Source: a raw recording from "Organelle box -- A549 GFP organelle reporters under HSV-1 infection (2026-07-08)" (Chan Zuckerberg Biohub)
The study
Live human lung adenocarcinoma cells (A549), each well carrying one GFP-tagged organelle marker, were left uninfected or infected with mCherry-tagged herpes simplex virus 1 (HSV-1) at MOI 3 and imaged on a spinning-disk confocal.

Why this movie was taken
It is one uninfected-control field (well D4), one of 18 control fields filmed with this marker beside 32 infected ones, as a baseline for comparison. It was not chosen for any event. Four panels show the same field. Top left: GFP-PEX3, marking peroxisomes, a maximum projection that may not span the cells' whole depth. Top right: label-free phase, one plane, reconstructed from brightfield. Bottom left: the virus's mCherry channel, one plane; no virus was added here. Bottom right: Hoechst (DNA), one plane. Scale 0.351 µm per pixel. There are 7 frames, at 0, 3, 6, 9, 12, 15 and 18 h after virus was added to the infected wells. Cells can move, divide or detach unseen between frames. Fluorescence is reduced in size, with fixed contrast and gamma 0.7; the brightest parts can saturate. Bleaching, drift and focus are uncorrected.

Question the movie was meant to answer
Without virus, what do peroxisome signal and distribution, cell shape, cell number and nuclei look like over 18 h, and does anything change?

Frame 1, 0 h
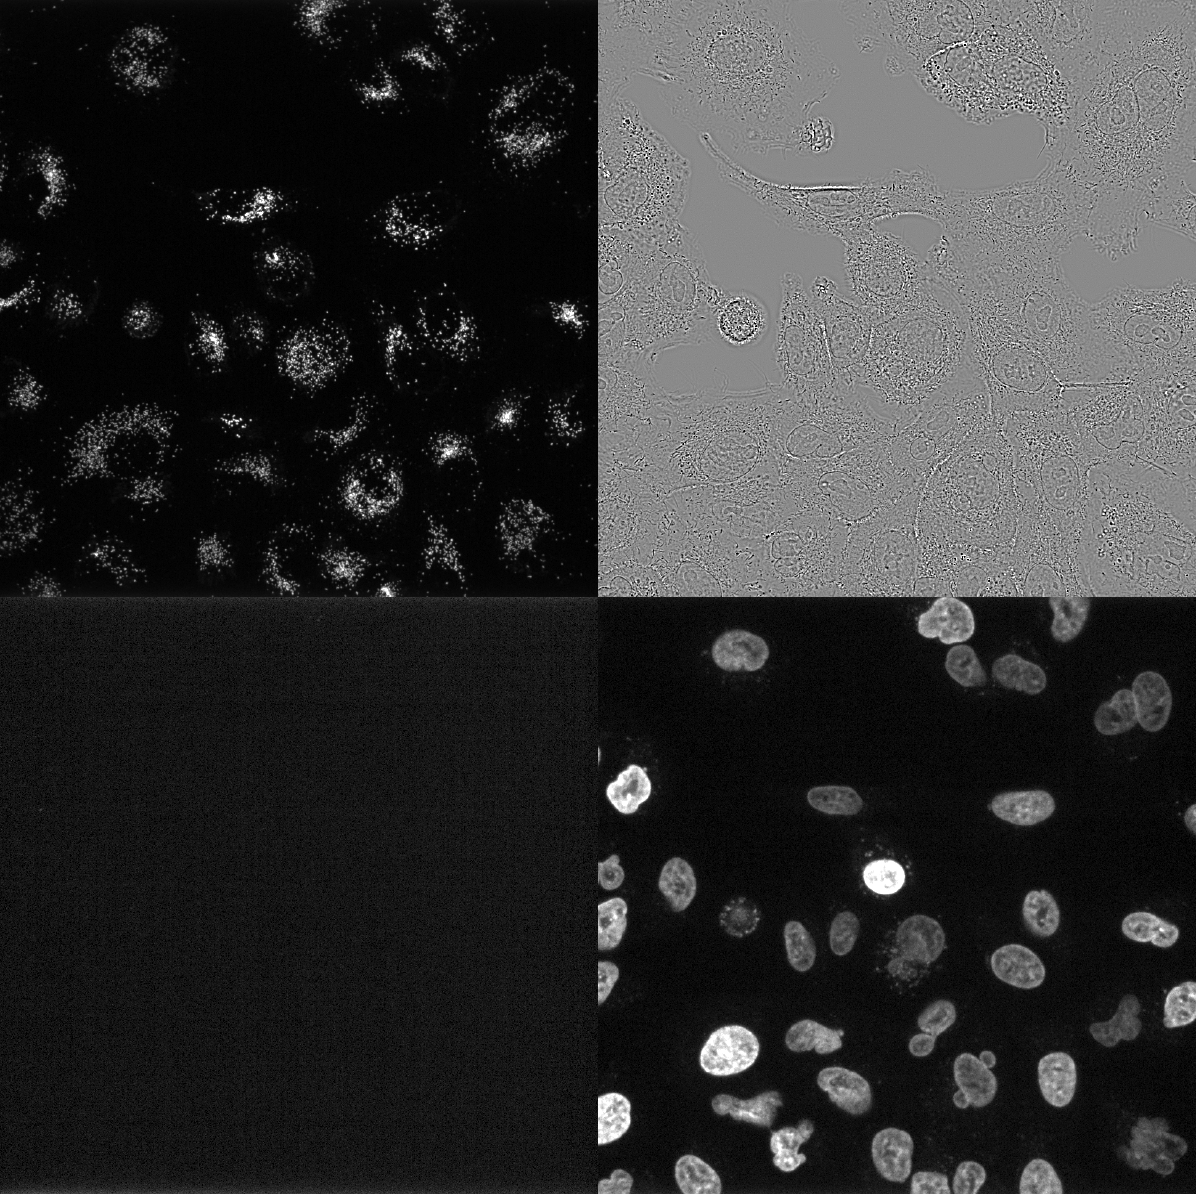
These A549 cells are lung-tumour epithelial cells whose peroxisomes break down very-long-chain fatty acids, help make ether lipids and handle hydrogen peroxide. PEX3 sits in the peroxisomal membrane and, with PEX19, inserts other membrane proteins there, so GFP-PEX3 marks individual organelles. Peroxisomes multiply by growth and fission and move partly along microtubules. In other work they also host antiviral MAVS signalling, and herpesviruses increase their number; this uninfected field shows how far they drift without virus.

At 0 h the cells form a spread, nearly continuous sheet with open substrate in the upper part, where one cell extends a long, thin process. Most cells hold many separate peroxisomes, ringing the nucleus or massed on one side of it, probably near the microtubule-organising centre. Brightness and number vary between cells, through expression, cell size or projected depth. The virus channel shows only background.

The culture is not uniform. Many nuclei are smooth ovals, but others are lobed or carry buds or micronucleus-like bodies, consistent with the chromosomal instability of a tumour line. One compact nucleus is intensely Hoechst-bright, perhaps condensed. A rounded cell has dim, speckled Hoechst signal without visible mitotic chromosomes, so it is probably dying or detaching, though it may sit out of plane.

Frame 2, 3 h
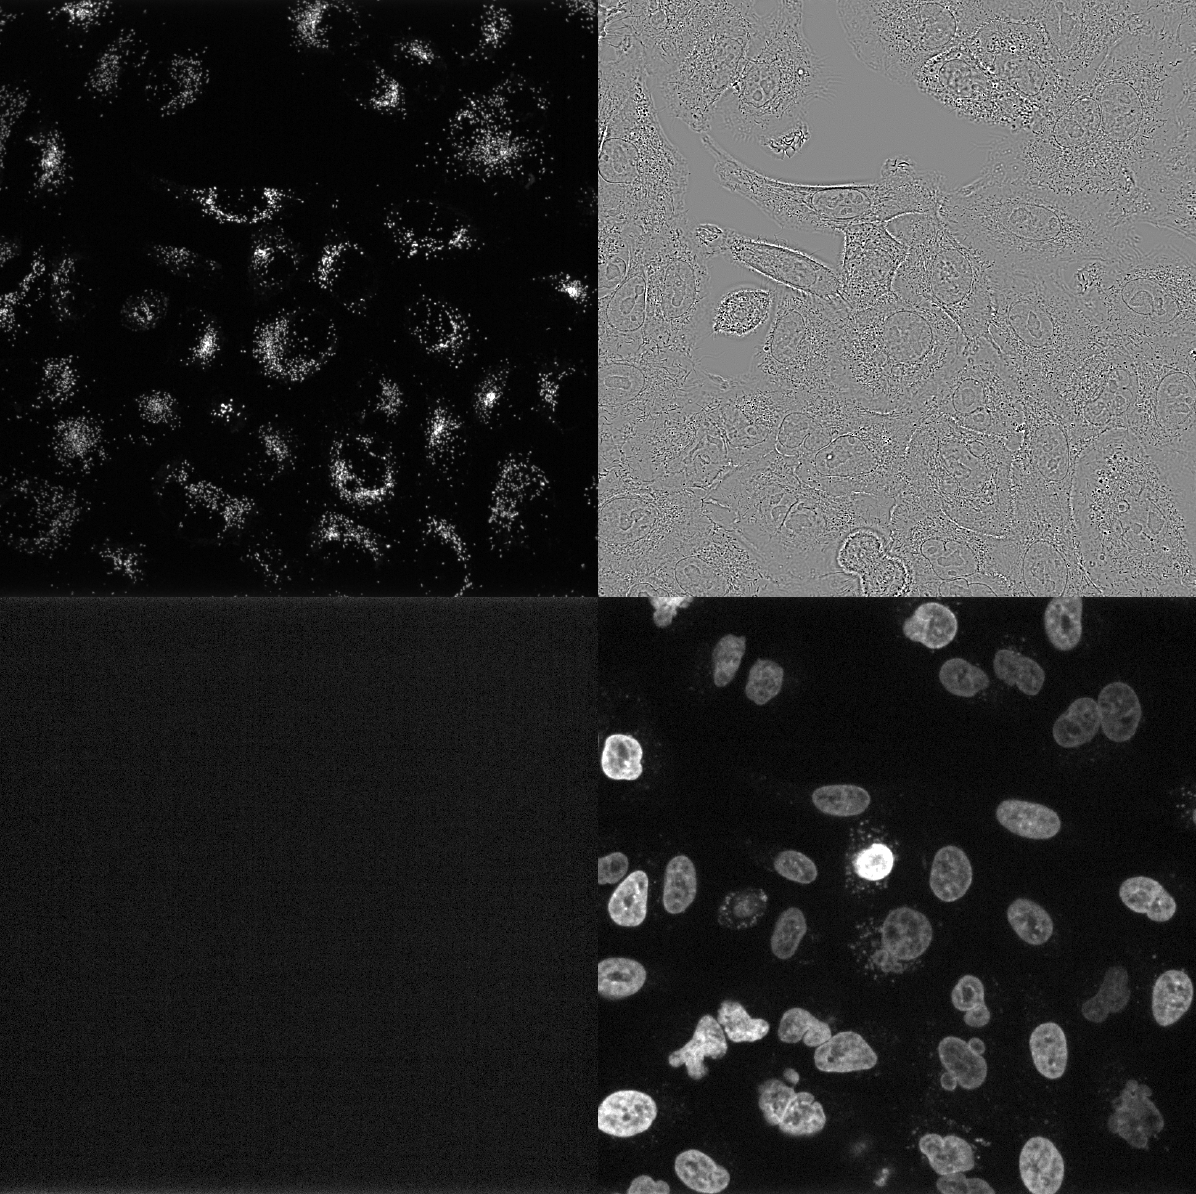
Uninfected cells divided, shared out peroxisomes and spread into open substrate over these 3 h, roughly halving the cell-free area from about 14% to 7% of the field. The spread cell at the upper left and the large cell with a Hoechst-bright nucleus at the lower left were each replaced by two smaller nuclei with separate peroxisome groups, so both probably divided unseen. The second pair is irregularly lobed, perhaps from faulty segregation or recent nuclear reassembly. A rounded, two-lobed cell at the lower edge, with a small Hoechst spot in each lobe, is probably in cytokinesis, its chromatin mostly out of plane.

Two other lobed nuclei at the lower left, apart at 0 h with their own peroxisome groups, now touch beside one peroxisome band. They may be recent daughters drawn together after incomplete cytokinesis, or neighbours crowding.

The rounded cell I called probably dying has elongated, with a dim nucleus and peroxisomes around it, so it may be respreading. The cell with the compact, Hoechst-bright nucleus stays attached and keeps its peroxisomes; the extranuclear Hoechst puncta already beside that nucleus are more numerous.

Elsewhere a large central cell's scattered peroxisomes now form a perinuclear crescent, without an obvious field-wide rise per cell. The virus channel remains at background.

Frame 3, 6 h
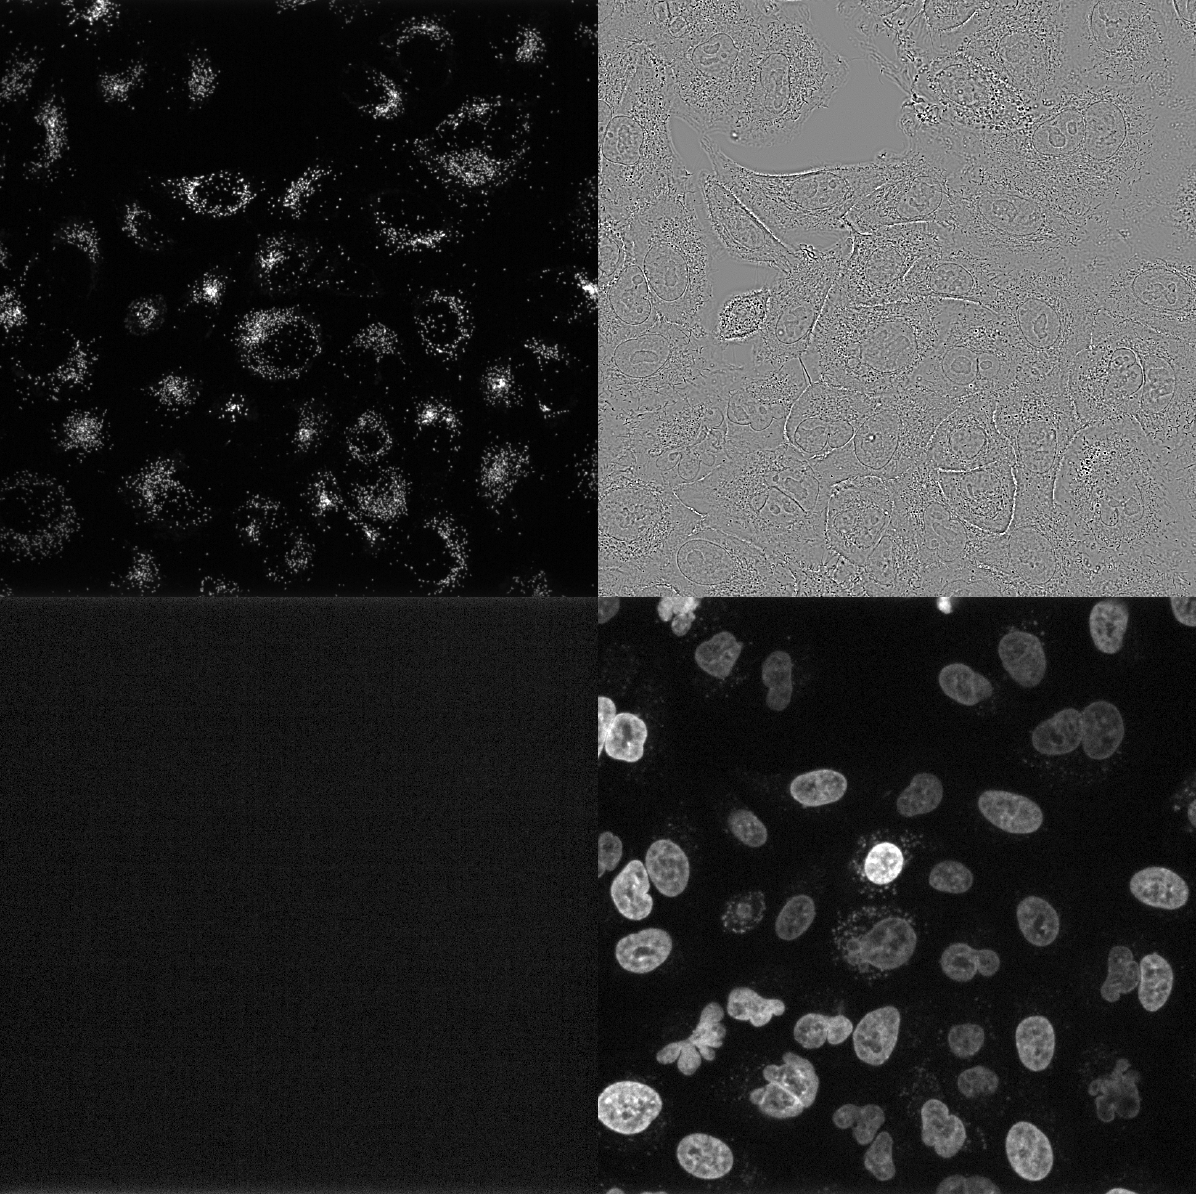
The uninfected sheet is still proliferating and closing its gap. The rounded two-lobed cell at the lower edge has flattened, and two small, indented nuclei now lie there, supporting cytokinesis. Nearby, the cell whose nucleus carried two micronucleus-like bodies probably divided unseen: two small round nuclei now have a distinct cell border between them and separate peroxisome groups. The micronuclei are no longer visible and may have been reincorporated or lie out of plane. Beside the Hoechst-bright nucleus, one large oval nucleus has also given way to two small ones, one with a compact peroxisome group and the other with few puncta, so this probable division shared peroxisomes unevenly. At the upper edge a cell with a lobed nucleus has been replaced by a domed cell with a dense, very bright Hoechst body, probably condensed mitotic chromosomes cut by the field edge.

The lower-left daughters' nuclei remain deeply lobed, one now petal-like, so brief reassembly is less likely than a persistent segregation or envelope defect. The Hoechst-bright nucleus shows chromatin texture now that its signal saturates less, which weakens my suggestion of condensation. The dim-nucleus cell stays compact and refractile, so I no longer think it is respreading.

Peroxisomes remain discrete; the elongated cell bordering the gap has a fuller perinuclear ring, suggesting redistribution. The virus channel stays at background.

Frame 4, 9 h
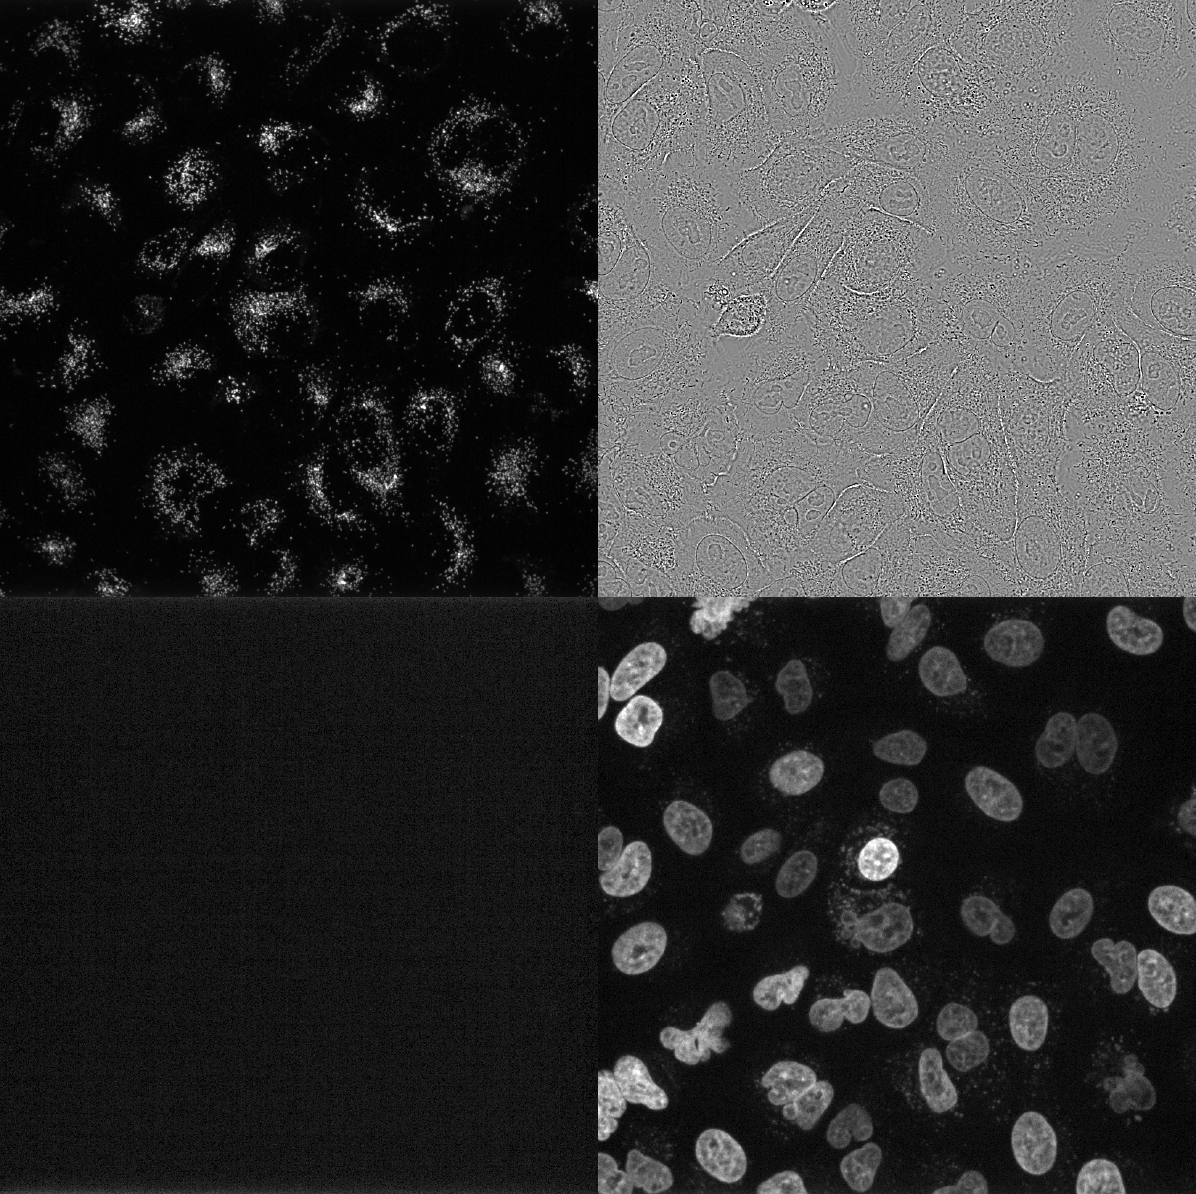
The uninfected sheet has largely closed its upper gap by collective movement: almost no cell-free area remains. Cells from both flanks have advanced while nuclei elsewhere shifted by only a few micrometres, so this is migration rather than drift. The formerly elongated cell at the gap edge has spread, with a rounder nucleus, and its perinuclear peroxisome ring is now a compact mass.

Proliferation continues. At the upper edge two ordinary nuclei lie where the dense Hoechst body was, so that cell probably completed mitosis. The large, bright nucleus near the lower-left edge has been replaced by two smaller, irregular ones, and its broad peroxisome ring by smaller groups.

The small round pair, separated at 6 h by a distinct border and holding two peroxisome groups, now lies touching inside one oval of peroxisomes, and the border is gone. The daughters therefore probably merged back into one binucleate cell after incomplete cytokinesis, though overlap is not excluded.

The petal-like nucleus stays lobed, favouring a lasting defect. The dim-nucleus cell remains refractile, now has bleb-like bodies beside it, and its GFP-PEX3 has dropped sharply, which strengthens the case for death without virus. Other cells keep discrete peroxisomes with no clear general increase; the virus channel remains at background.

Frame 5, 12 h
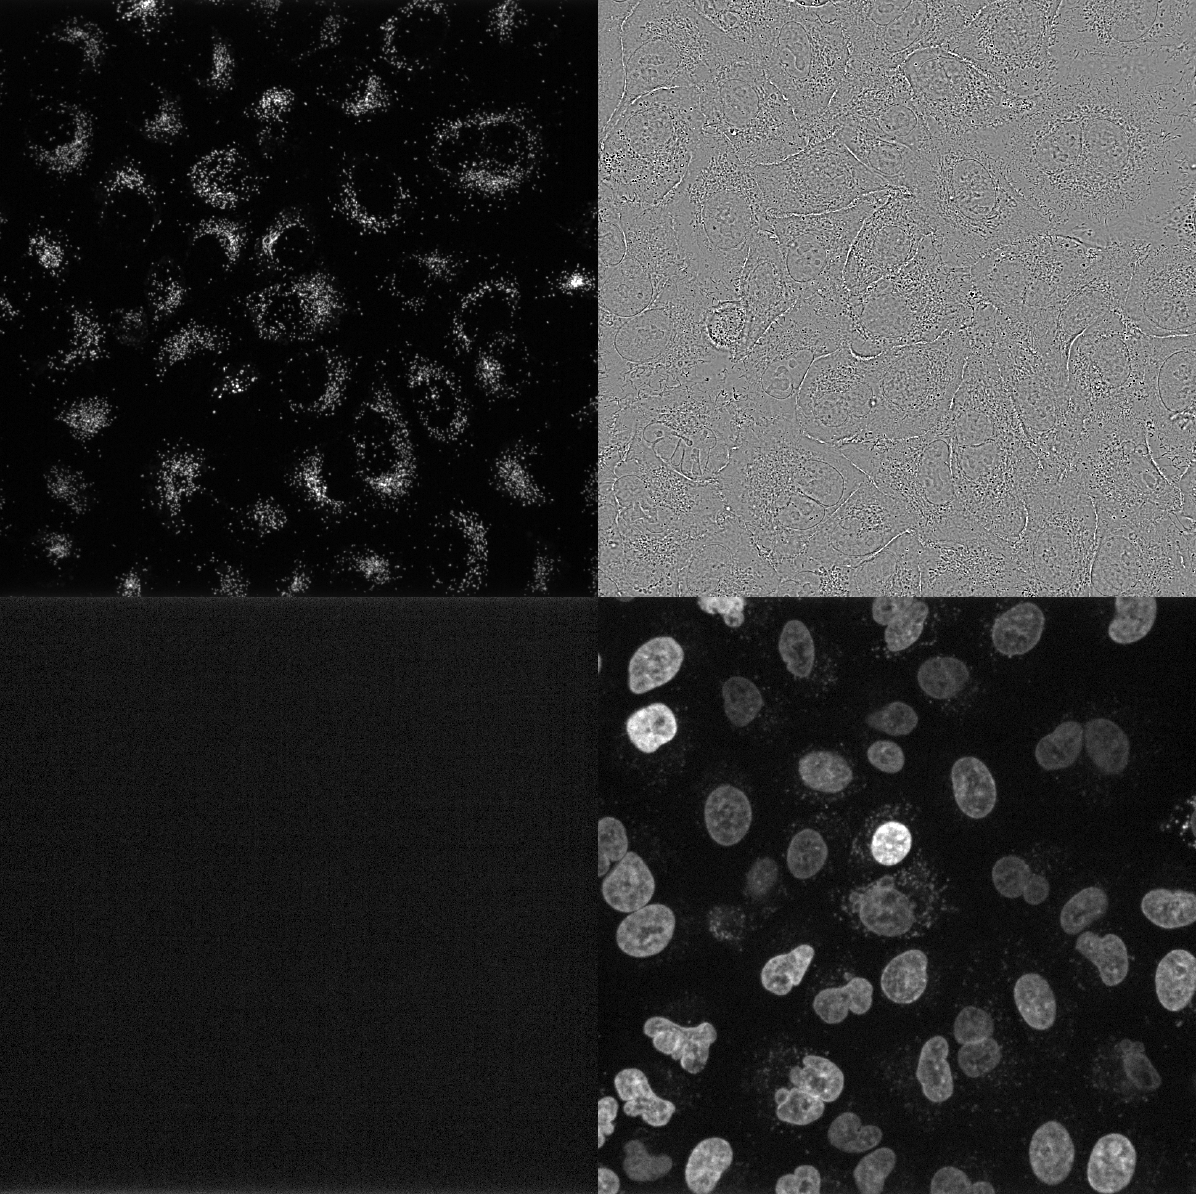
The uninfected sheet spent this interval rearranging more than multiplying: nuclei shifted within it, but I see no clear new division, although 3 h gaps could hide one. Several cells redistributed peroxisomes around their nuclei. At the upper left a compact mass became a broad crescent, as might follow from cell spreading and microtubule reorganisation, with no need for more organelles.

The small touching pair still shares one peroxisome oval, strengthening the case for failed cytokinesis over overlap. At the upper right, two adjacent nuclei likewise sit inside one large, more even peroxisome ring, so that cell is probably binucleate too. The petal-like nucleus remains lobed, and the large central nucleus keeps its buds, showing that abnormal nuclei persist in attached cells.

The dying cell has shrunk to a small rounded body with dimmer, speckled Hoechst and little GFP-PEX3, consistent with continuing breakdown. The virus channel stays at background, so all this variation is baseline behaviour.

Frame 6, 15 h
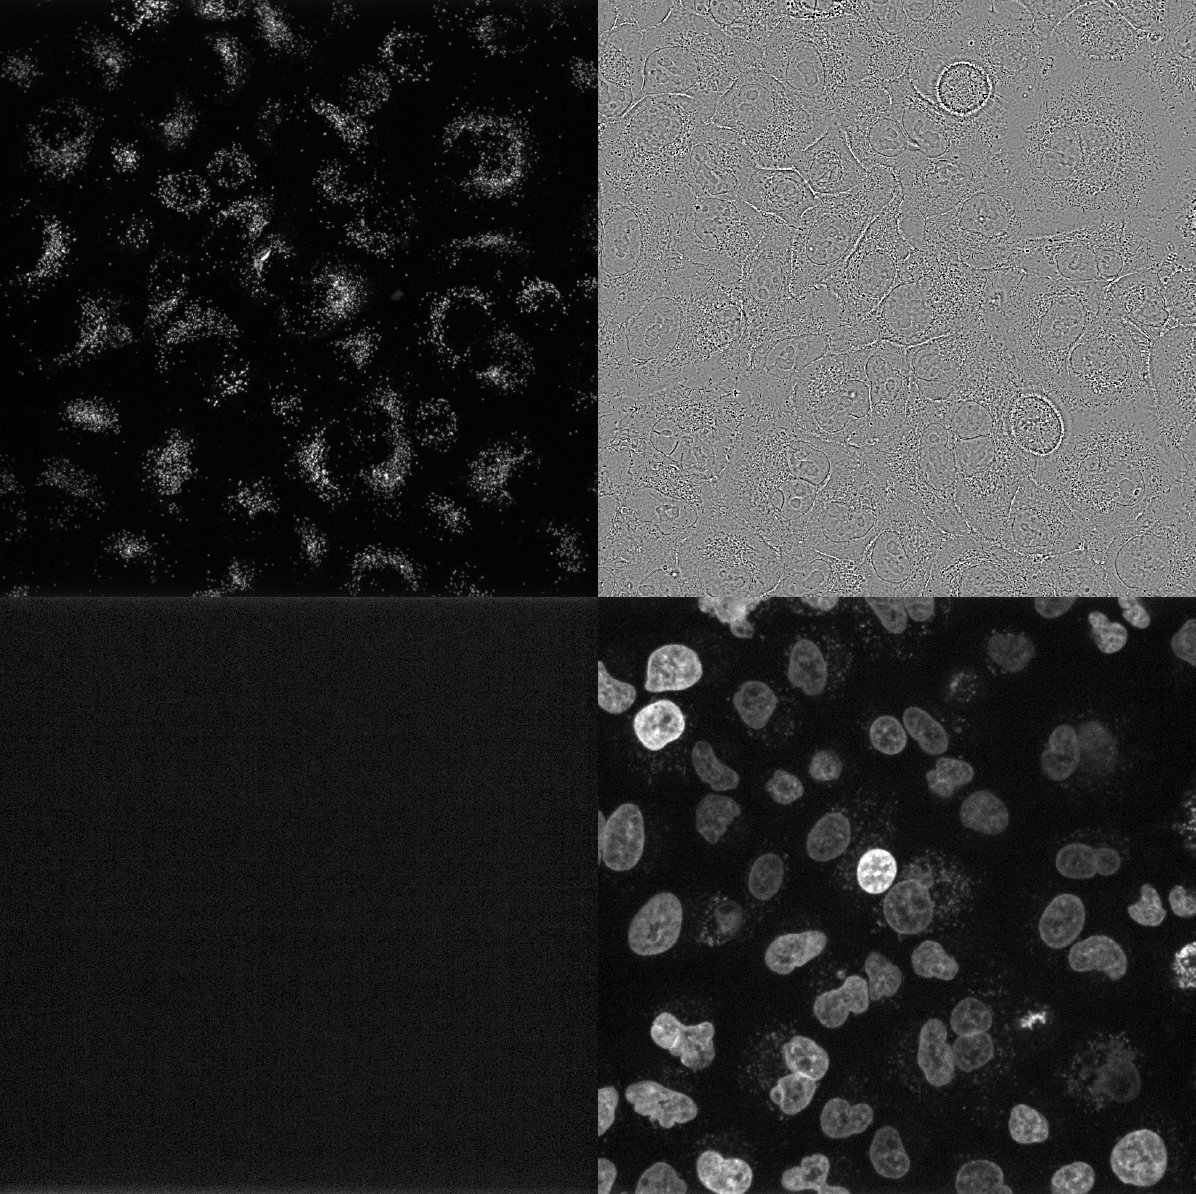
The uninfected sheet is proliferating strongly again: nuclear profiles rise from about 50 to just over 60. Left of centre, two nuclei that each lay in a single peroxisome group have probably divided unseen, since each is replaced by two smaller nuclei with separate peroxisome groups. Nuclei below centre, right of centre, and near the upper-right and right edges probably did the same. Some sharing looks uneven: below centre, one daughter has a much smaller peroxisome group than its sister.

The lower-right cell gives the clearest view of mitosis so far: it has rounded up, its oval nucleus has become a compact, ragged chromosome mass, probably at prometaphase or metaphase, and its perinuclear peroxisome ring has become discrete puncta spread through the cell. Such dispersal could help both daughters inherit organelles; in HEK293 and HeLa cells mitotic peroxisomes instead gather near the spindle poles (PMC2633614), and no such pair of clusters is evident here. A cell cut by the right edge also has bright, condensed chromosomes. A second rounded cell, near the top, has scattered peroxisomes but only dim Hoechst, so it is probably mitotic with its chromosomes out of plane.

The presumed dying cell is less refractile and shows a dim nucleus with surrounding puncta, so continuing breakdown is less secure. The petal-like nucleus and binucleate cells persist, and the virus channel stays at background.

